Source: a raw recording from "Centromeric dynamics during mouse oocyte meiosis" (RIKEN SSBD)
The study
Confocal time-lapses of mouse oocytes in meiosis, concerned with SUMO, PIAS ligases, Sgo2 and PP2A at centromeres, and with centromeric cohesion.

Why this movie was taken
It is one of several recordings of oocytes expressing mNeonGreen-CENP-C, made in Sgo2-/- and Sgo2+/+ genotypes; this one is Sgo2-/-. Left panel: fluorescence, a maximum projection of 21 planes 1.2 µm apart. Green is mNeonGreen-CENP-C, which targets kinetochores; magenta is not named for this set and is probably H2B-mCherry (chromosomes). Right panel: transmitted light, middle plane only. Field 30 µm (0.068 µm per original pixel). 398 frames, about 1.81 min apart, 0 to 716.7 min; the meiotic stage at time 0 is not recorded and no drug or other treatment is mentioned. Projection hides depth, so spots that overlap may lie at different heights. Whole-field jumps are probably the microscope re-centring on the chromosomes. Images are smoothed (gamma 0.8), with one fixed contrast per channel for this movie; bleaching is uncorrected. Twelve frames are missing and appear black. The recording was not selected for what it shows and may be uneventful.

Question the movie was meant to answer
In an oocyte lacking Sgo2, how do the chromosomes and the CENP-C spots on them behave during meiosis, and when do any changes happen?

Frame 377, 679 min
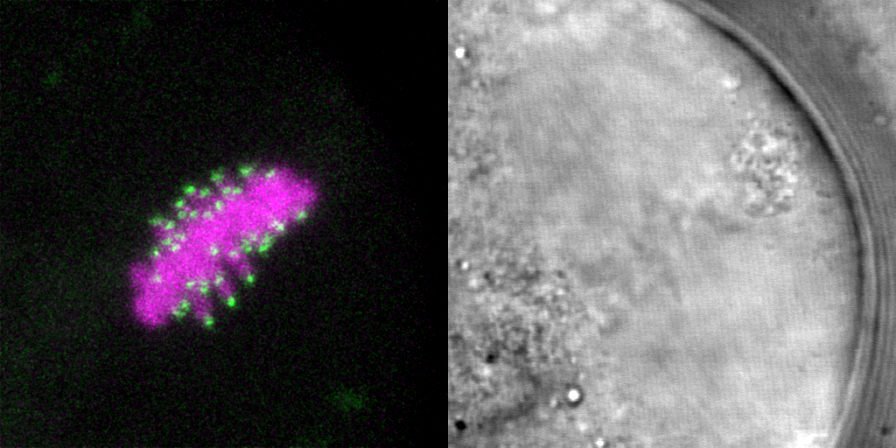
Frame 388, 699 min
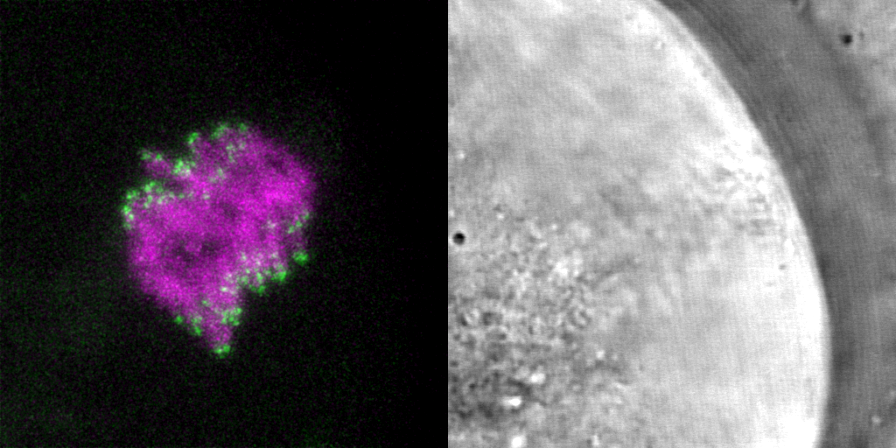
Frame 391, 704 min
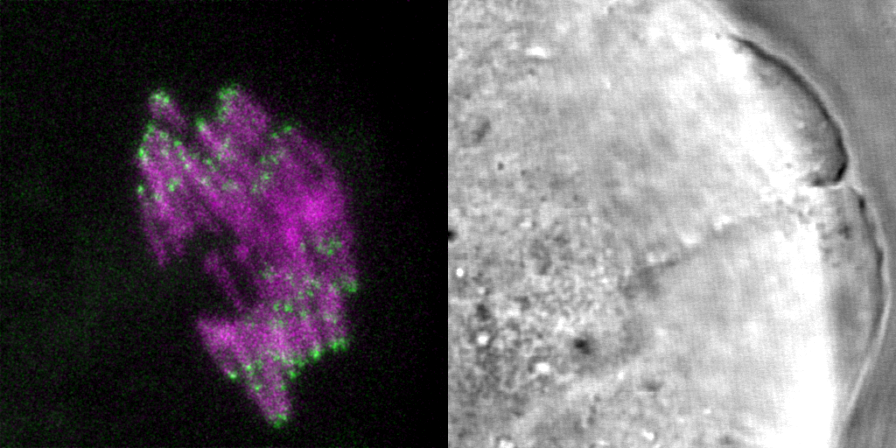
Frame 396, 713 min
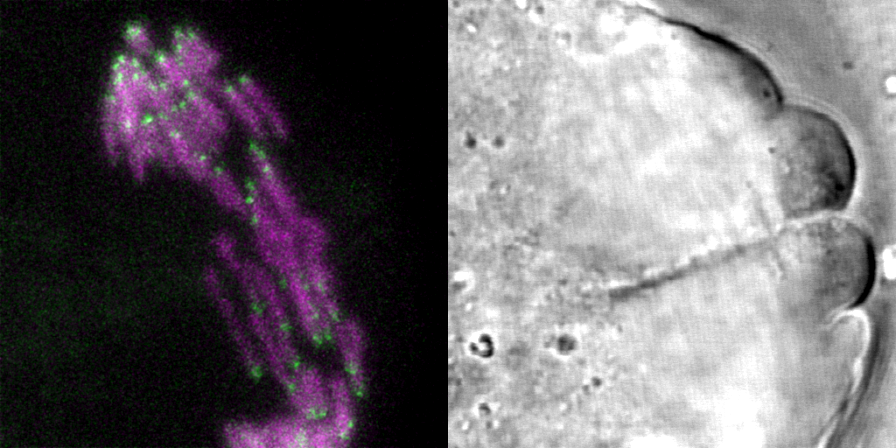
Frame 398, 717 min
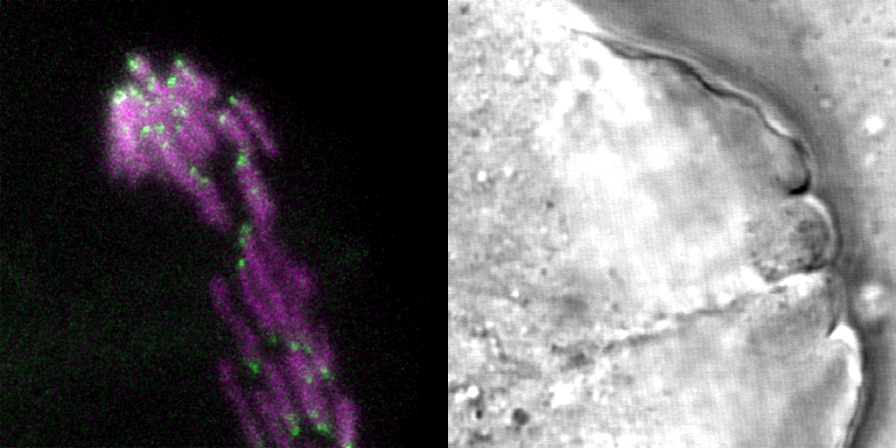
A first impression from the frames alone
Sister kinetochores appear to split in the same few minutes as arm release. Frames: at 695 min CENP-C forms compact spots along both plate faces. By 699-704 min there are many more, smaller and dimmer spots (notes: about 35 to nearly 60 to nearly 70), still grouped in two poleward fronts. Established: Sgo2 protects centromeric Rec8 from separase at anaphase I. Inference: without it, centromeric and arm cohesin may be lost almost together, with sisters splitting at anaphase onset rather than later while still travelling to the same pole. The persistence of common fronts suggests that co-orientation set up in metaphase outlasts sister cohesion. Less overlap as the chromosomes spread could inflate the count.

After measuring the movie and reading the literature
Without Sgo2, kinetochore spots multiply at anaphase onset
In three of three mouse eggs lacking the cohesion guardian Sgo2 that were filmed dividing, about 40 kinetochore spots became about 70 to 85 within minutes of the chromosomes parting, while the one normal egg filmed dividing showed a smaller and briefer rise.

The decisive tests are missing: no sister pair was followed in depth and cohesin was not imaged. What can be tested is the number of CENP-C spots through anaphase.

In a normal oocyte the first division parts homologous chromosomes while sisters stay joined at their centromeres, protected by Sgo2. In this oocyte, which lacks Sgo2, compact spots line the plate until frame 385 and then break into many small ones. The count is 42.0±3.0 before, matching 40 unresolved sister pairs, and 69-85 from frame 388 to 393. The rise begins as chromosome area begins to grow, within 2-4 minutes. Both other Sgo2-/- oocytes that divided do the same, 42.7 to 67-79 and 39.4 to 69-82, making 3 of 3. A fourth never divided.

The control is a single wild-type oocyte from another session. It is not flat: its count rises from 44.1 to 63-64, then falls to 57, 53 and 49, helped later by chromosomes leaving the field. Its doublets stay tight on paired dyads. Part of the mutant rise is therefore ordinary resolution of doublets, and projection can contribute to the size of the jump, since spreading reduces overlap. The rest is larger and lasting in the mutants.

Several measurements do not help. The plateau depends on threshold (47 to 109 from frame 388), and with a noise-scaled threshold the wild-type peak of 65-66 nearly reaches the main movie's 65-69, separating only later at 74-76. Nearest-neighbour spacing never clearly exceeds its value before onset. Wild-type spots also dim. Summed signal rises late, so conservation is not proven.

I still favour loss of centromeric cohesion together with arm cohesion, at about 85%, mainly because it has been shown directly. Rec8 staining in Sgol2-/- oocytes finds all cohesin pools vanishing at anaphase I onset, and the same paper shows that bivalents keep co-orientation after centromeric Rec8 is cut (PMC8629431). Another says sisters fall apart in anaphase I without Sgo2 (PMC5612927). That co-orientation outlasts cohesion in these movies is compatible with the two poleward groups but untested; some spots trail.

The finding is therefore real but already known; only the live timing adds detail. The probable source paper, Ding et al. 2018, could not be read. PMC5612927 also says single sisters are not seen on anaphase I spindles of Sgo2 knock-outs. Trailing one-spot rods here might contradict that, but the wild-type oocyte has such rods too, so this remains a weak lead for z-stack tracking.

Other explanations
1) Projection: less overlap as the set spreads. For: wild type shares part of the rise (44 to 64). Against: wild type spreads as far (about 200 µm²) without a lasting rise to about 80 at the 0.35 threshold, and counts of about 42 before onset leave few pairs hidden. Sole cause: about 6%; contributes to the size. 2) Still-joined sisters resolved as doublets, by stretch or by the kinetochore individualisation that normal oocytes undergo in late anaphase I (PMC12436617). For: wild-type doublets; mutant spacing at 0 to +3 frames (0.54-0.61 µm) equals wild type (0.51-0.57 µm). Against: larger, lasting counts in 3 of 3 mutants, and wider spacing than wild type at +6 to +7 in the main movie (0.72-0.81 against 0.60 and 0.47 µm), though neighbours need not be sisters. Sole cause: about 8%. 3) Noise from thresholds on dim spots: real at low thresholds (up to 308 peaks), cannot explain the pictures; about 1%. 4) Separation long before anaphase: counts are flat at about 42 in the 13 measured frames before onset, although unresolved loosening is not excluded.

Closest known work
Nearest: PMC8629431 (Ogushi 2021; opened). Fixed Sgol2-/- mouse oocytes lose arm, pericentromeric and centromeric Rec8 simultaneously at anaphase I onset; in wild type the centromeric pool lasts until telophase I, when sister kinetochores split; co-orientation of bivalents persists after centromeric Rec8 is cut. Same mechanism and timing; what differs is live CENP-C counting at 1.8 min instead of fixed Rec8 staining. PMC5612927 (El Yakoubi 2017; opened): sisters fall apart in anaphase I without Sgo2; also says single sisters on anaphase I spindles do not occur in Sgo2 knock-outs. PMC3816256 (Rattani 2013; opened): cohesion loss at the first division, scored on metaphase II spreads. PMC12436617 (opened): normal kinetochore individualisation in late anaphase I. PMC8013787 (opened): background. Left as new: only the frame-by-frame live timing, in 3 oocytes.

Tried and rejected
Fixed-threshold counting (up to 308 peaks). Mutual-nearest-neighbour spacing: noisy, mixes sisters with neighbours, and showed no clear rise above the earlier value in the main movie. Summed thresholded signal as proof that signal is conserved: it rises late, so not used. Thin rods as proof of single chromatids: also present in wild type. 180129 L3 and Sgo2+/+ L5 contain no anaphase. Later frames of 180129 L6 show scattered small chromosomes that look like single chromatids, unquantified; they fit cohesion loss but do not time it.

